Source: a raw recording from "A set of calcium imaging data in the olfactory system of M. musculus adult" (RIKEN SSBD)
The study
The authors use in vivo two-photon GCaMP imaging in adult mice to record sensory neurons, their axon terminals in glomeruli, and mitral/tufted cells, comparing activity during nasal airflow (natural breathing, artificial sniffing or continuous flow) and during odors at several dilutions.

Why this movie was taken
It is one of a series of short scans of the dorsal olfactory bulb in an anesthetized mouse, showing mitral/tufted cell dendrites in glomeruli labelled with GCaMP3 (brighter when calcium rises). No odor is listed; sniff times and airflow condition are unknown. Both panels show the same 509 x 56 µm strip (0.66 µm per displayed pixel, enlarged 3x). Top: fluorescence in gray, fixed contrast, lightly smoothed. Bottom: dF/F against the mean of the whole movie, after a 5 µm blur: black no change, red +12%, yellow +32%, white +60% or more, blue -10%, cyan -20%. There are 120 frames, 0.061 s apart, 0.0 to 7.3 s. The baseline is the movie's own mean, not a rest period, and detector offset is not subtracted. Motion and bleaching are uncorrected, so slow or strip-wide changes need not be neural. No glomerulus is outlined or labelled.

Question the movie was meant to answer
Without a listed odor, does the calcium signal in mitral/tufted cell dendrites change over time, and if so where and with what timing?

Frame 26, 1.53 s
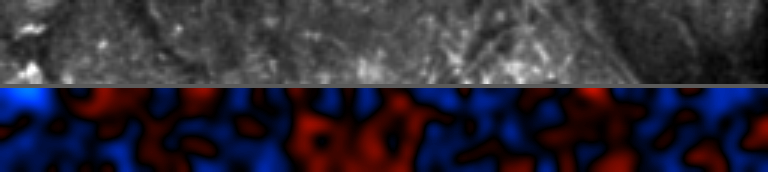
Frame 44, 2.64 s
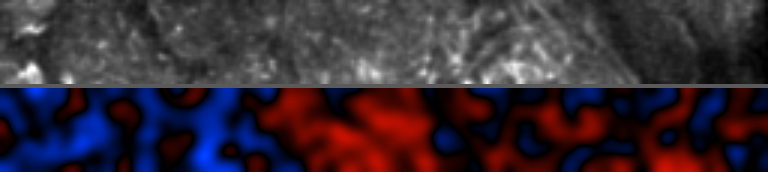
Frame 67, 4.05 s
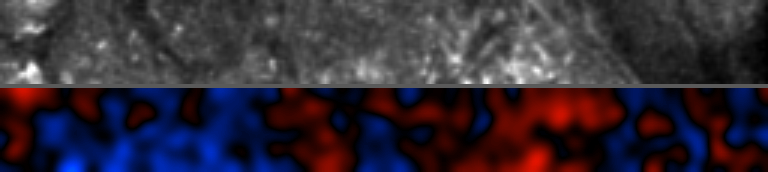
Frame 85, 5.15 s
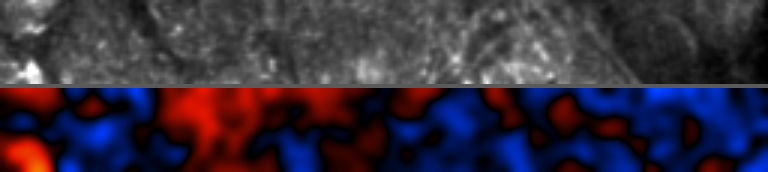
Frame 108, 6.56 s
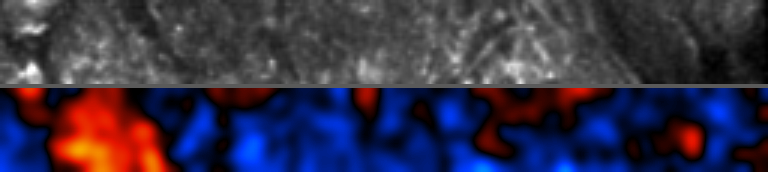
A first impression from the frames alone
Irregular local rises peak near the trough of the 2.9 Hz swing seen in the other zones. Seen: the gap zone stays high at 0.61-0.80 s, 5.15-5.21 s and 6.26 s, and part of it at 1.84 s. The clump zone peaks near 4.84 s and at 6.56-6.63 s. In most of these frames the oblique-band and mid-strip tissue is falling or below its mean (band peaks at 0.55, 5.03-5.09, 6.07 and 6.44 s). Known: mitral and tufted cells, and different glomeruli, can prefer different phases of the breath. Inference: these two glomeruli may be sparsely active but locked to a late or opposite phase of the same rhythm, which the notes treat as irregular. There are only about five or six events, and long-lasting rises will overlap a trough by chance.

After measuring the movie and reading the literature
Smell-map patch lags its neighbours, not opposite
In an anesthetized mouse given no listed odor, one weakly active patch of the smell map follows its neighbours' 2.9-per-second rhythm about a fifth of a cycle late rather than in opposition, and each of three sibling recordings also holds one late patch, while a second irregular patch shows no measurable link to the rhythm.

What is missing comes first. There is no airflow record, so breath phase itself cannot be tested, and neither glomerular identity nor the cell type behind each zone is known. Sibling zones were chosen after looking at phase maps.

Mitral/tufted dendrites in this strip show a strong 2.9 Hz rhythm without a listed odor, probably breathing. Two patches on the left are irregular. The clump patch has two clear rises of 14% at 4.85 and 6.56 s; the gap patch has three of 7-9% at 0.74, 5.09 and 6.26 s. They are bounded by sharp zone edges and motion is at most 0.1 pixel, so they are very likely local calcium events.

Four of these five peak late, at 123-178 degrees after the band peak; the fifth is at 54 and the proposed 1.84 s event is not a rise. Peak grouping is not beyond shifted controls (p=0.27, antiphase p=0.064), though it reaches about 0.03 at three of four automatic thresholds. The rises last 0.2-0.4 s, more than half a cycle for most, so a peak in the trough need not mean an opposite drive.

The gap and the clump now separate. The gap's continuous signal lags the band by 81 degrees (53-110), and by 68 with events removed. The lag is similar in both halves of the movie, with locking p=0.0007, although only 46 degrees behind mid-strip. Its event onsets fit but four events prove nothing alone (p=0.23). The clump has no continuous locking (p=0.99). With three detected events, all peaking near the trough (p=0.027), it stays undecided: chance overlap is likeliest.

One late zone also appears in 3 of 3 siblings, at 68-82 degrees. In _05, six of six onsets fall at 4-17 degrees, and in _71 seven of seven within 45; in _87 five events scatter and the lag drifts from 43 to 100 degrees. A weak zone in _71 has three of five onsets near the trough, which is inconclusive.

I therefore favour zone-specific timing with a late, weakly locked gap zone, at about 65%. Exponential decay alone does not remove the lag under assumed time constants, but longer discharge may contribute. Frames span 63 degrees, which limits precision.

This is a known kind of result: Ackels et al. report diverse no-odor sniff phases and weak locking of mitral cells. The likely source, Iwata et al. 2017, could not be opened. What remains new is small: single-cycle examples of late, sparse tuft zones, and one zone of nine in _05 that fires on about every second cycle, unconfirmed.

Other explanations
1. Truly opposite-phase zones (about 7% for gap, about 12% for clump). For: 4 of 5 main peaks at 123-178 deg; clump 3 of 3 near the trough, p 0.027; antiphase p about 0.03 at three of four thresholds; a weak candidate in _71. Against: gap lag CI 53-110 excludes 180; onset antiphase p 0.99-1.00; clump has no continuous locking; no sibling zone is significant.
2. Rises unrelated to the rhythm that overlap troughs by chance, lasting 0.2-0.4 s (about 15% for the gap, and the leading reading for the clump). For: five peaks p 0.27; gap event onsets alone p 0.23; clump locking p 0.99. Against for gap: continuous locking p 0.0007, kept with events removed.
3. Motion, focus or breathing artefact (about 4%). For: a 2.85 Hz lateral shift exists. Against: at most 0.1 pixel, sharp zone borders, different lags in adjacent zones. Axial focus change was not measurable.
4. Slower decay or longer discharge with the same drive timing: part of the lag, not excluded. Simulation with assumed kinetics: longer drive moves the half-rise 47 to 141 ms and the peak 117 to 317 ms.
5. Mitral-rich versus tufted-rich tufts: not testable here.

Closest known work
Nearest opened: PMC7378796, Ackels 2020. Same: anesthetized mice, no odor, two-photon GCaMP, OSN glomeruli and M/T cell bodies lock to the sniff with different phases; 67.5% of tufted and 17.8% of mitral cells locked, mitral calcium peaks broadly spread. Differs: M/T cell bodies with GCaMP6f and sniff averages with recorded airflow; here M/T tufts with GCaMP3, phase against neighbours, single cycles. Left as new: only single-cycle examples of weak, late tuft zones.
PMC6597857 (opened): MTC odor-inhalation responses vary in latency and duration; clean-air responses rare; 0.25 Hz artificial inhalation.
PMC8059884 (opened): glutamate onto MT dendrites varies in latency and duration by glomerulus; spontaneous no-odor transients shown.
PMC3432043 (opened): rat M/T cells, 36.1% respiration-synchronized without odor.
PMC3610170 (opened): odor-evoked MTC calcium modelled as summed sniff responses.
PMC13116878 (opened): glomerulus-specific basal levels, partly airflow-driven; not phase.
PMC5179112 (abstract only): respiration-locked M/T bursts without odor.
Iwata 2017 (not available): likely source and perhaps closest.

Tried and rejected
Opposite-phase peaks: threshold-dependent; significant only for the clump's 3 events. 1.84 s as an event: zone mean below zero. Motion as cause: at most 0.1 px. Clump as a locked zone: p 0.99, lag differs between halves and strip halves. My earlier claim that the clump belongs to the late class: dropped. My earlier claim that gap event onsets are shown to be phase-locked on their own: dropped (N=4, p 0.23). Late events in every sibling: not so in _87 (half-rises -104, -65, 134, 9, 39). _71 x 195-222: half-rises 167, -16, 162, 147, -113, p 0.62, locking p 0.145; inconclusive. Scattered band light as the source of the gap lag: would be in phase, 0-27 deg (inference). Alternate-cycle firing in the main gap and clump: lag-1 -0.18 and +0.10. Search refused, none left.
Could processing produce it? The movie-mean baseline cannot shift timing between zones; the 5 um blur mixes only close neighbours; the 61 ms sampling coarsens phase; zone choice by eye is the main selection risk.

